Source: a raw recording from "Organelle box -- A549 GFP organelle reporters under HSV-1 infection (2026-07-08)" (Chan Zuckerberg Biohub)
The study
Live A549 human lung adenocarcinoma cells, each well carrying one GFP organelle marker, were left uninfected or infected with mCherry-tagged herpes simplex virus 1 (HSV-1) at MOI 3 and imaged on a spinning-disk confocal.

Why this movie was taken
It is one of 32 infected fields (wells B3, C3) filmed with this marker, alongside 18 uninfected fields (A3, D3), as a collection for following organelles during infection. It was not chosen for what it shows. Top left: GFP-TOMM70 (mitochondrial outer membrane), maximum projection that may not span the whole cell depth. Top right: label-free phase. Bottom left: viral mCherry, which fills infected cells. Bottom right: Hoechst (DNA). The last three are single planes. Seven frames, at 0, 3, 6, 9, 12, 15 and 18 h after virus was added; 0.351 µm per pixel. Cells can move, divide or detach unseen between frames. Fluorescence has gamma 0.7 and fixed contrast; the brightest parts can saturate. Bleaching, drift and focus are uncorrected. Fields of one well may overlap and are not independent replicates.

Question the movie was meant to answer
Do the mitochondrial marker, cell shape, viral mCherry and nuclei change over 18 h after virus is added, and if so when and in which cells?

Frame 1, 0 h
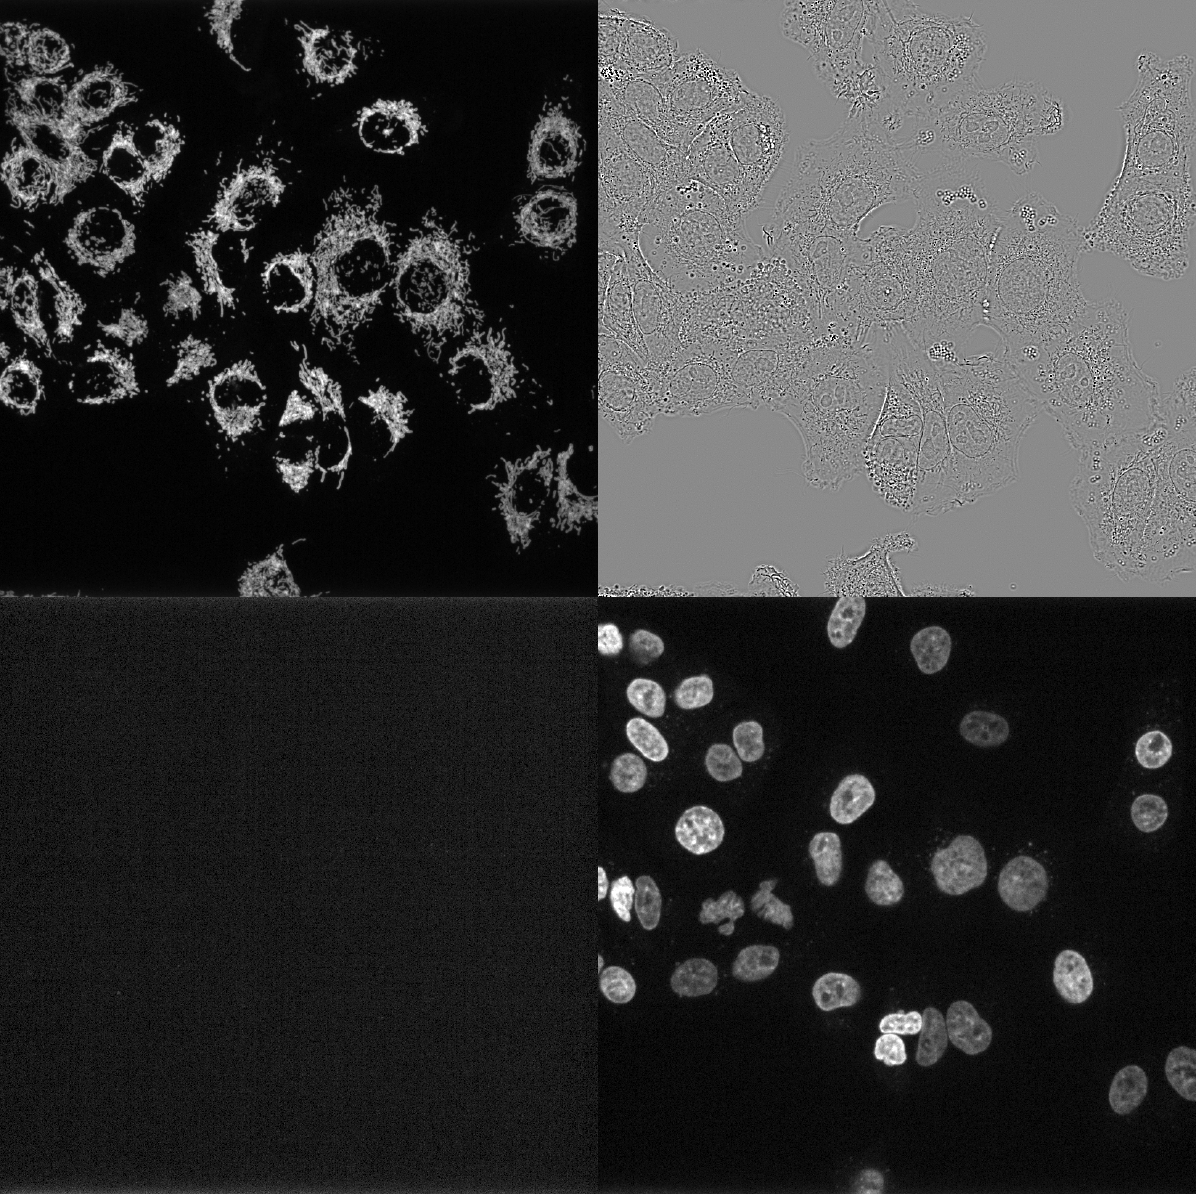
A549 cells are epithelial-like lung carcinoma cells that spread flat and grow in islands. TOMM70 sits in the mitochondrial outer membrane as an import receptor, so GFP-TOMM70 traces the network that cells continually fuse, divide and move along microtubules. HSV-1 is known to enter by membrane fusion, ride microtubules to nuclear pores and release its DNA into the nucleus, where it transcribes and replicates. Viral mCherry should therefore report viral gene expression, after a delay. The experiment asks whether mitochondria, cell shape and chromatin change as that program runs, and in which cells. At MOI 3, random delivery predicts that about 5% of cells receive no infectious particle.

At 0 h the cells show no sign of productive infection: mCherry is at background everywhere, as expected before viral protein can be made. Mitochondria form filamentous networks, dense around nuclei and looser toward the periphery. Cells are spread and adherent, with thin margins and clusters of refractile vesicles or droplets. Most nuclei are oval, with textured chromatin and dark regions that are probably nucleoli. A neighbouring pair of ragged chromatin masses lies in flat, granular cytoplasm, so these are probably multilobed interphase nuclei, which uninfected A549 fields also contain, rather than mitoses. Another cell region holds compact, bright, lobed nuclei. Irregular nuclei therefore predate any viral effect.

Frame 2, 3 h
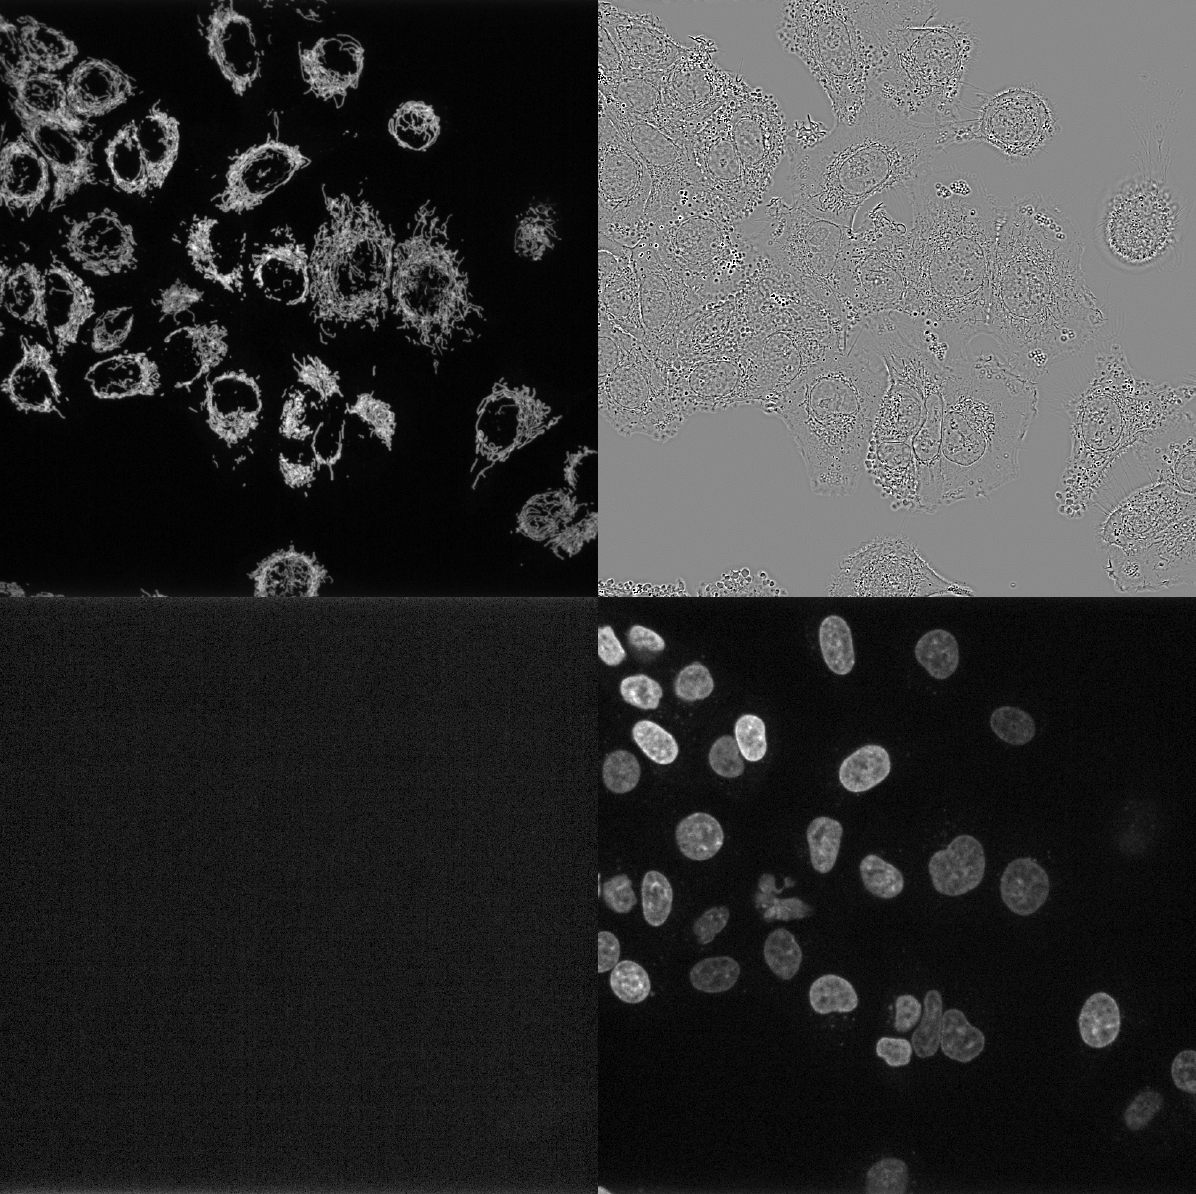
At 3 h the infection is almost silent: mCherry is at background except in one cell at the lower right margin, where it has just risen above it. The first viral protein is therefore appearing there, while entry and immediate-early transcription may be under way elsewhere.

Most cells remain spread, but some at exposed margins have pulled in. One rounds up, drawing its mitochondria into a compact ring. Where two flat neighbours were, one rounded cell now trails retraction fibres, its DNA faint and probably above the focal plane; the other is unaccounted for. Early infection or detachment could explain this.

Mitochondria lengthen rather than fragment. Tubules are longer and more joined in many cells, including the large central pair, and connected pieces are on average about a third longer than at 0 h. Uninfected fields show no such change, so early infection probably shifts the balance toward fusion.

The bright lobed nuclei have dimmed and smoothed, consistent with daughters decondensing after division. One ragged, probably multilobed nucleus persists. Many nuclei show less distinct nucleolar gaps, as in other infected fields but not uninfected ones, so this is possibly an early viral effect, though focus could contribute.

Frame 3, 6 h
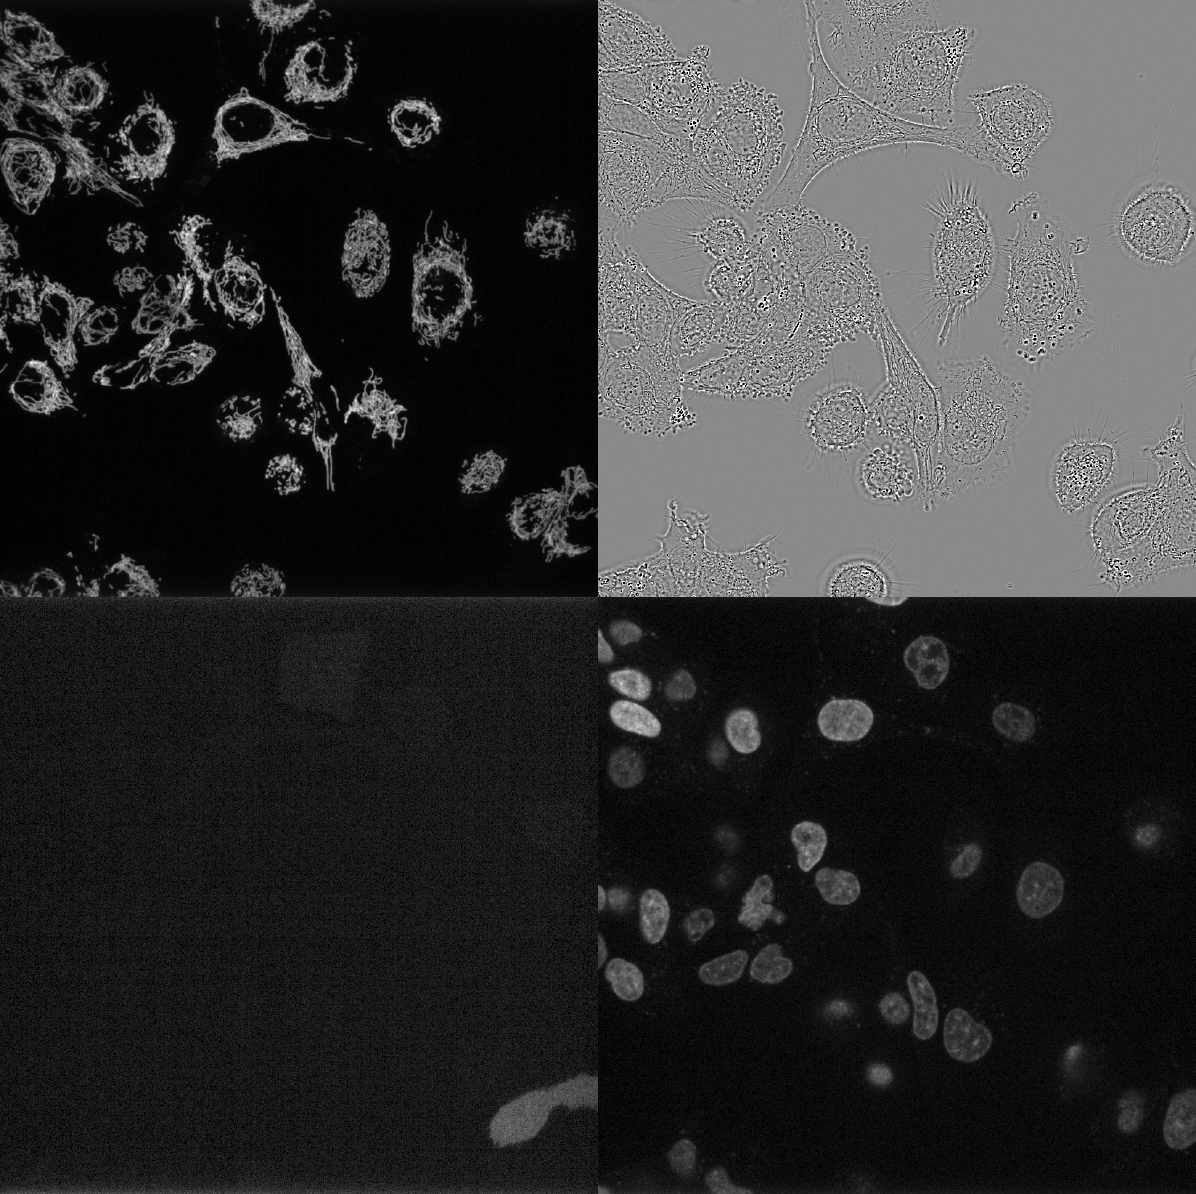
Infection has now reached readily detectable viral protein synthesis, but unevenly: mCherry fills the cell at the lower right margin, is weak in a flat cell near the upper edge, and only just exceeds background in that cell's right-hand neighbour and the round right-hand cell. That spread in timing probably reflects differences in viral dose and in how fast genomes begin transcription; similar infections elsewhere show onset differing by more than 3 h between cells (PMC5671993). The upper cell stays spread and keeps tubular mitochondria, while its chromatin shows larger dark gaps, possibly early replication compartments or just nucleoli.

Cell shape changes far more widely than mCherry. The cell sheet retracts and gaps open: cells cover about 58% of the field, down from 66% at 3 h, while uninfected fields keep spreading. One of the large central pair contracts, leaving retraction fibres and packing its mitochondria into a compact oval; other mCherry-negative cells round up, their DNA blurred. Early infection below mCherry detection is the likeliest cause. The upper right-hand neighbour that rounded at 3 h has partly respread.

Mitochondria follow shape: two rounded lower cells hold mostly short fragments, suggesting fission, whereas stretched neighbours align long tubules along their processes.

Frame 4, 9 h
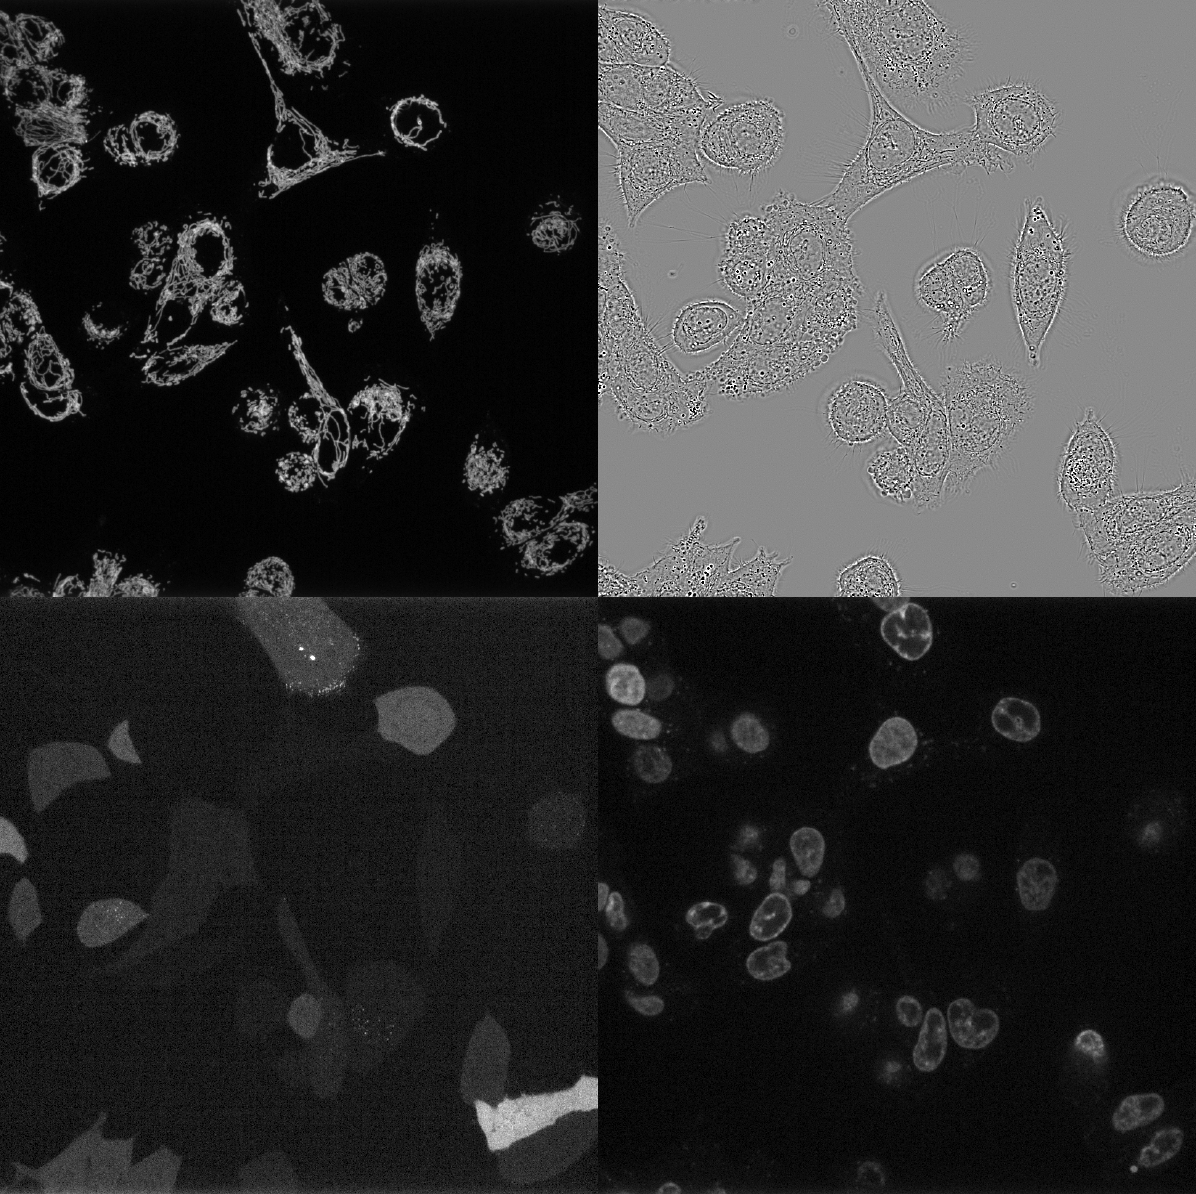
Viral gene expression has spread from a few cells to much of the field, still at very different levels. The brightest cell is the earlier marginal one. The flat upper cell has caught up, with mCherry puncta near its nucleus and along its edge, possibly clustered viral product.

Nuclei are now changing too: in that upper cell, its right-hand neighbour, a rounded cell left of centre and several others, chromatin lines the rim around large dark interiors. This fits replication compartments displacing host chromatin (PMC6832731), and strengthens that reading of the upper nucleus at 6 h.

The sheet has contracted further, to about half the field. Mitochondria respond less uniformly. The rounded cell's gather into a one-sided crescent and the right-hand neighbour's form a sparse perinuclear ring, while the upper cell and stretched cells keep long tubules. Fragments persist in rounded cells with little mCherry, so fission does not simply track viral expression.

The contracted central cell, still mCherry-negative, now shows two mitochondrial lobes and two faint nuclei. It could have divided unseen, be binucleate or be two overlapping cells; no condensed chromosomes were caught, so its contraction need not have been mitotic.

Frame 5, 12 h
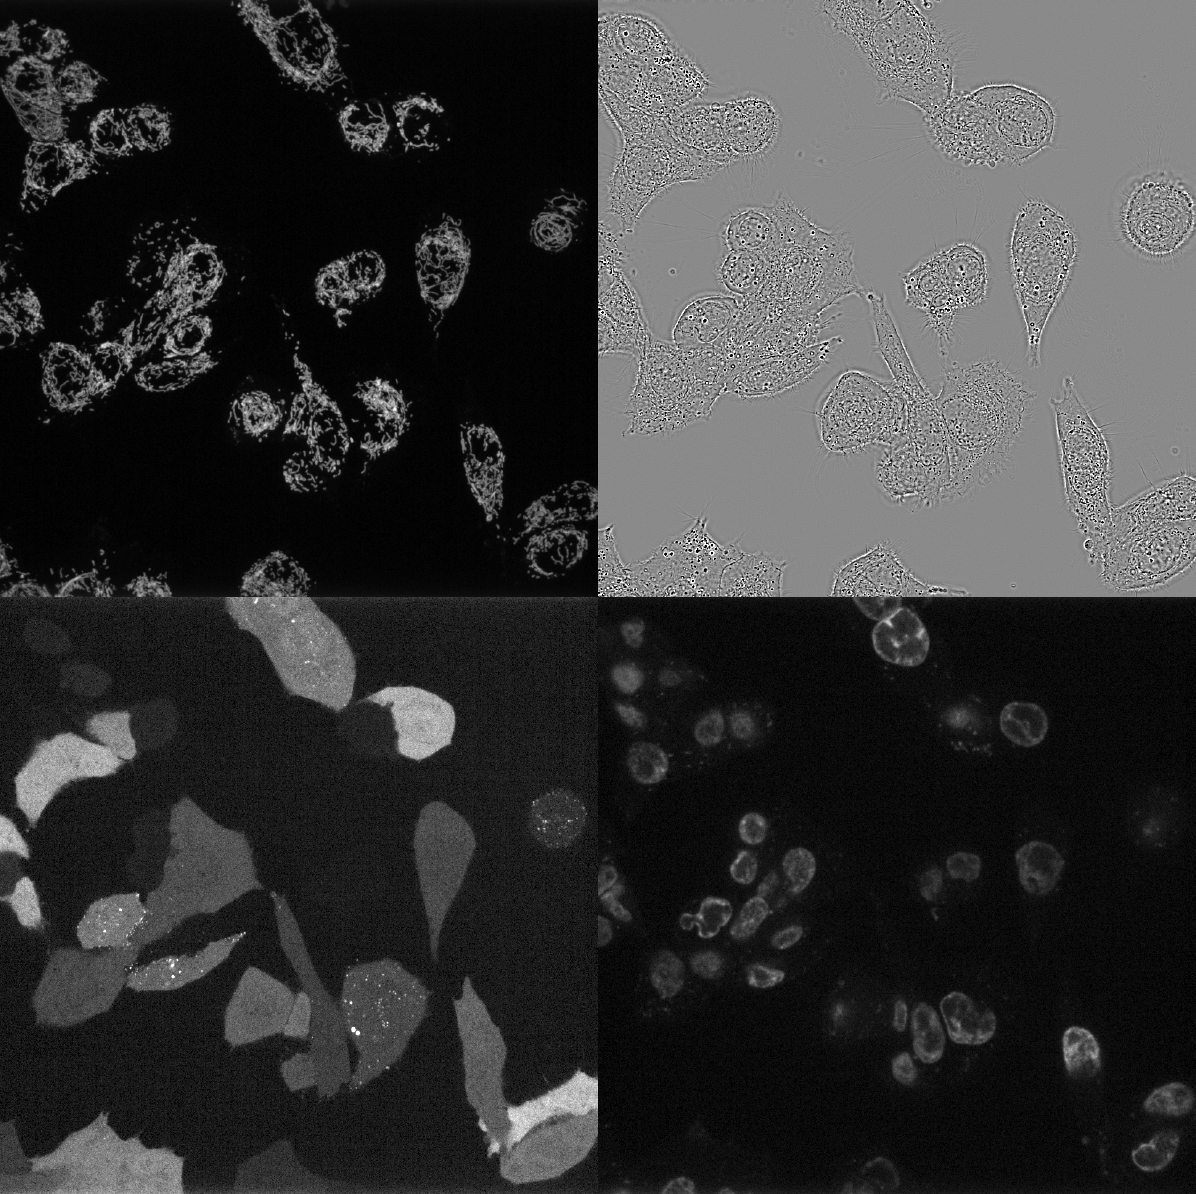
Viral expression is now field-wide and climbing: cells that were faint at 9 h, including the spindle-shaped cell and the lower cluster, fill with mCherry, while the upper cell's right-hand neighbour brightens strongly. Several cells stay near background, so infection remains unsynchronised or has missed some.

Cells are probably also fusing. The lower-left area, negative at 9 h, now matches the large left-central cell's mCherry with no step between them, and mitochondrial strands run across the junction, as expected if their cytoplasm has joined.

Bright mCherry puncta multiply in the left-central pair, the lower flat cell and the round right-hand cell. They could be viral assemblies or mCherry in degradative vesicles. The upper cell loses its edge puncta as its diffuse signal rises.

Mitochondrial pieces shorten across the field, most clearly in the spindle-shaped cell, suggesting more fission or less fusion. The nearly mCherry-negative stretched cell also retracts against its bright neighbour and packs its mitochondria into a clump, so contraction does not require strong expression.

Rim chromatin around dark interiors persists in the upper and right-hand nuclei and appears in more left-central nuclei, consistent with continuing replication. The two-nucleus central cell, still mCherry-negative, has not separated, so it may be binucleate.

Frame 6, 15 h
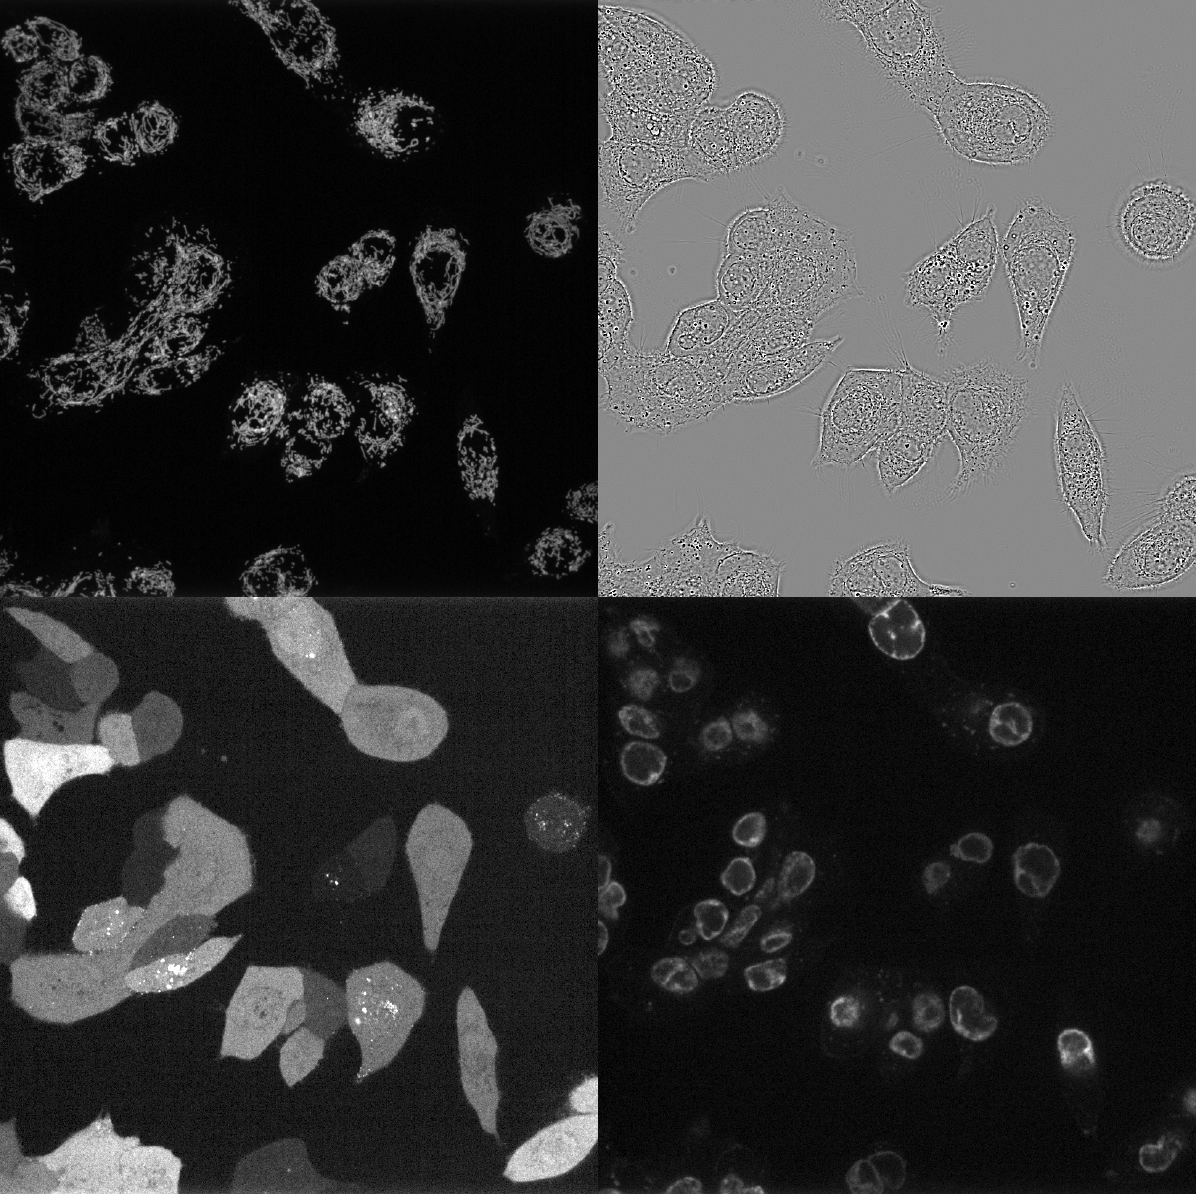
Late infection now reaches most remaining cells. The upper-left cluster, near background at 12 h, turns mCherry-positive in several cells, and rim chromatin around dark interiors appears in many more nuclei, especially left of centre, consistent with spreading replication compartments, though sharper focus may contribute.

The upper cell's bright right-hand neighbour and its dim companion have very probably fused. One rounded outline covers about the area of both, their mitochondria form one mass with no loss of total GFP, and the even mCherry sits close to what mixing the two cytoplasms would give. One nucleus is clear, with a faint out-of-focus patch where the companion's lay. HSV-1 glycoproteins gB, gD and gH/gL are sufficient to fuse cells elsewhere (PMC10892784).

Puncta in the slender left-central cell and the lower flat cell become larger and cluster inward, suggesting vesicle trafficking or coalescence. The spindle-shaped cell loses its long process, and its mitochondria gather near the nucleus.

The central cell called possibly binucleate at 12 h now shows two faint mCherry levels and two mitochondrial groups, so it is more likely two cells, perhaps daughters.

